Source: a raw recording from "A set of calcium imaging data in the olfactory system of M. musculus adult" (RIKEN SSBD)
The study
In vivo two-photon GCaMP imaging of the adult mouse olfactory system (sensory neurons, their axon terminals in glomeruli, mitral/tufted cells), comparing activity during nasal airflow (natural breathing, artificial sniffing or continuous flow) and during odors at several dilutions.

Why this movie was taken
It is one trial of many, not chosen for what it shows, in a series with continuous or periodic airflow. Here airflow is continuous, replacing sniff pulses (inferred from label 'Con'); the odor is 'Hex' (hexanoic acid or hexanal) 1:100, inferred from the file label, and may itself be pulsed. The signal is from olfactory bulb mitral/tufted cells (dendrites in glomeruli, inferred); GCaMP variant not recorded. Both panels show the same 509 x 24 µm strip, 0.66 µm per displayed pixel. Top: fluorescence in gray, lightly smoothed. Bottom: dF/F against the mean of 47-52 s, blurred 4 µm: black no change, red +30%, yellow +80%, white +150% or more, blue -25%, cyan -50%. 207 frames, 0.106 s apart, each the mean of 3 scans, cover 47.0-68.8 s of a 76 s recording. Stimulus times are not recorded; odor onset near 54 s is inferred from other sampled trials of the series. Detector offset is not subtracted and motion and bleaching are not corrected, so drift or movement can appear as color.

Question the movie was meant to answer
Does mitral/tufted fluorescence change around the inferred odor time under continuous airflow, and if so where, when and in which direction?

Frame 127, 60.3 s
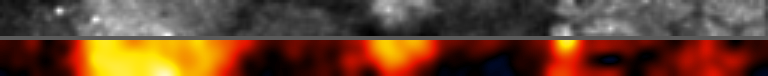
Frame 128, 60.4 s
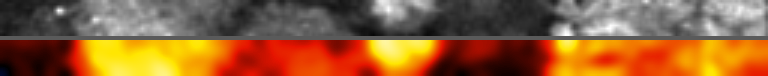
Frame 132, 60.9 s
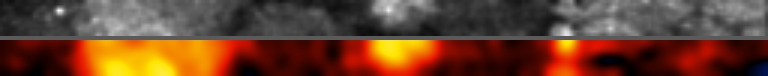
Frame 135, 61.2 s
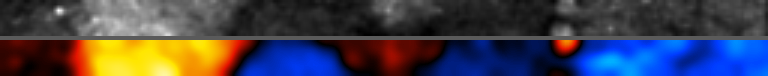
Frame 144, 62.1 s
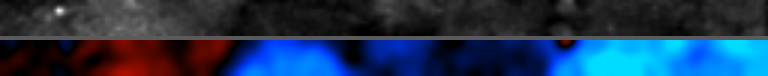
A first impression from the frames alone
The far-end glomerulus's sag disappears when its neighbours miss a burst, as if each sag were active inhibition tied to the pulse. Seen: after 56 s this territory sags whenever the others burst, to about +48% at 60.7 s, and crests in their troughs. When the burst due after 60.9 s fails, it crests near +86% at 61.1 s and is still strongly raised at 61.3 s, about when the next sag was due. It then falls smoothly to about +10% at 62.1 s, more slowly than it sagged during the odor. Established: the unforced decay of calcium and GCaMP limits how fast the signal can fall without an active process. Inference: the missing pulse acts as an omission test. It favours pulse-locked lateral or feedforward inhibition in each cycle over simple late excitation, which should fall equally fast with or without the next pulse. Lingering input after the train could also slow the last decay.

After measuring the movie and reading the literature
Skipping one pulse spares a glomerulus its dip
In one mouse smell-center patch that dips whenever its neighbors flare with a rhythmic odor pulse, the dip came much more weakly in all four recordings when a pulse was skipped, so the dip seems to need the pulse, but whether inhibition in the brain or a stall in the nose causes it was not tested.

The cause of the dip cannot be settled here: there is no imaging of sensory terminals, no block of inhibition, no omission in mid-train and no other dilution. What can be tested is whether the dip needs the pulse.

One glomerular territory (L, left end) behaves opposite to most of its neighbors. Each 0.6 s pulse makes them flare; L then dips and crests in their troughs. When the burst due near 61.0 s fails, L falls at 0.9 units per second in the next 0.2 s, against 2.2-2.9 for the five pulses before. Over four movies the fall was steeper with the pulse in 20 of 20 late pulses. Movement, clipping, repeated frames and display processing do not explain this.

Several measurements limit it. Against the first five pulses of each train, only 11 of 20 are steeper than the omission, because early pulses excite L and the dip builds over a few cycles. In the main movie the total drop over 0.4 s is within the normal range; only its early slope differs. In the two continuous-flow movies the omission is simply the end of the train, so lingering odor could slow the fall.

The two periodic-flow movies are the stronger test. One tick is skipped in all territories at odor end, then the rhythm resumes. L's drop was 0.8-1.0 before, 0.35 and 0.27 at the skip, and 0.76 and 0.82 at the next tick (2 of 2). Lingering input alone does not predict this return. A valve effect at odor end remains possible.

Lateral inhibition specifically is not shown. L's later undisturbed fall is as fast as the sags, so ending its drive briefly would suffice. After the odor, dips stay nearly full when the broad neighbors' bursts are weakest, and fade as L fades while those bursts do not. But the bright cluster bursts strongly then and its bursts also track the dips, so it may be an inhibitor; unseen glomeruli outside the strip may be too.

Two accounts are nearly level (inference): inhibition in the bulb at each pulse, or sensory neurons driven into block at each pulse and recovering in gaps. Published work cuts both ways: blocking GABA receptors alters how these cells follow pulses, calcium suppression usually mirrors reduced glutamate input, and sensory neurons lose spikes with rapid repeats.

Inhalation-linked suppression, even with clean air, is known. Left as new, in what I could open, are the phase inversion of an excited territory and the skipped-pulse comparison, in one territory. The probable source paper was not readable, and may plot it.

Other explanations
(1) Peripheral, about 0.40: sensory neurons of a very sensitive receptor enter block or strong adaptation at each pulse and fire again in the gaps. For: early in-phase response that inverts within a few cycles, strong and prolonged response; loss of spikes with prolonged depolarization is known (PMC8092659). Predicts the same omission result. Against: sags persist at post-odor ticks, presumed clean air, though residual odor is possible.
(2) Late excitation only, with the last fall slowed by lingering odor, about 0.10: fits much of the train and could explain the two continuous movies, where the omission is just the end of the train; does not predict the bracketed skip in 2 of 2 periodic movies. A flow or odor change when a valve switches at odor end could still contribute to that skip; untested.
(3) Pulse flushes residual odor from L's sensory neurons, about 0.05: fits post-odor ticks; fits poorly under continuous flow.
(4) Movement, scatter, clipping, under 0.02. The static dot moved up to about 1.3 px between epochs in periodic movie Hex_31 and whole-frame shift averaged 0.7 px after odor in main; the antiphase region is about 120 px wide with a sharp border, so this is too small.
(5) Indicator saturation, under 0.05: saturating models leave the misfit.

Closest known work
Nearest opened: PMC6597857 (passages read): two-photon imaging of mitral/tufted cells with artificial inhalation; sparse inhalation-linked suppression, and phasic suppression linked even to clean-air inhalation. Same: pulse-locked falls, including with presumed clean air. Left as new: an excited territory that inverts its phase during a train, and the skipped-pulse comparison.
PMC8059884 (passages read): mitral/tufted calcium suppression nearly always accompanied by reduced glutamate input; prolonged glutamate responses exist. Supports a possible input origin; no skipped pulse.
PMC9145232 (passages read): mitral/tufted cells follow 2-20 Hz odor pulses; GABA-A clamping changes coupling at 2 Hz in 10 of 15 cell-odor pairs, in both directions. Electrophysiology, no antiphase glomerulus in passages read.
PMC6397952 (passages read): cells selective for odor decrements, from sniff to sniff.
PMC11908152 (passages read): preprint; high-affinity glomeruli non-monotonic with concentration, explained by interglomerular inhibition and input saturation; no pulse timing.
PMC8092659 (passages read): sensory neurons unreliable with rapid repeats.
PMC3098702 (Ghatpande and Reisert 2011): tried, not openable.

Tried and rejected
Processing of the raw data: averaging 3 scans (0.106 s) and blurring can soften slopes but applies equally to all cycles; one omission slope spans about two frames, so single-event timing is coarse. The analysis uses the gray panel, not the dF/F panel, so baseline division and the 4 um blur cannot create it. ROI averaging: 8-px blocks agree in 239 of 240 across four movies (not independent, one event per movie). The excerpt includes the whole train and tail. The strip excludes the rest of the bulb, so unseen glomeruli could be the inhibitors. Movement, clipping, duplicate frames, saturation, excitation-only kernel: see checks.
Rejected: the reader's speed argument (L falls as fast later without pulses), and my own draft claim that sag size follows L's activation rather than neighbors, because cluster C was not separable.

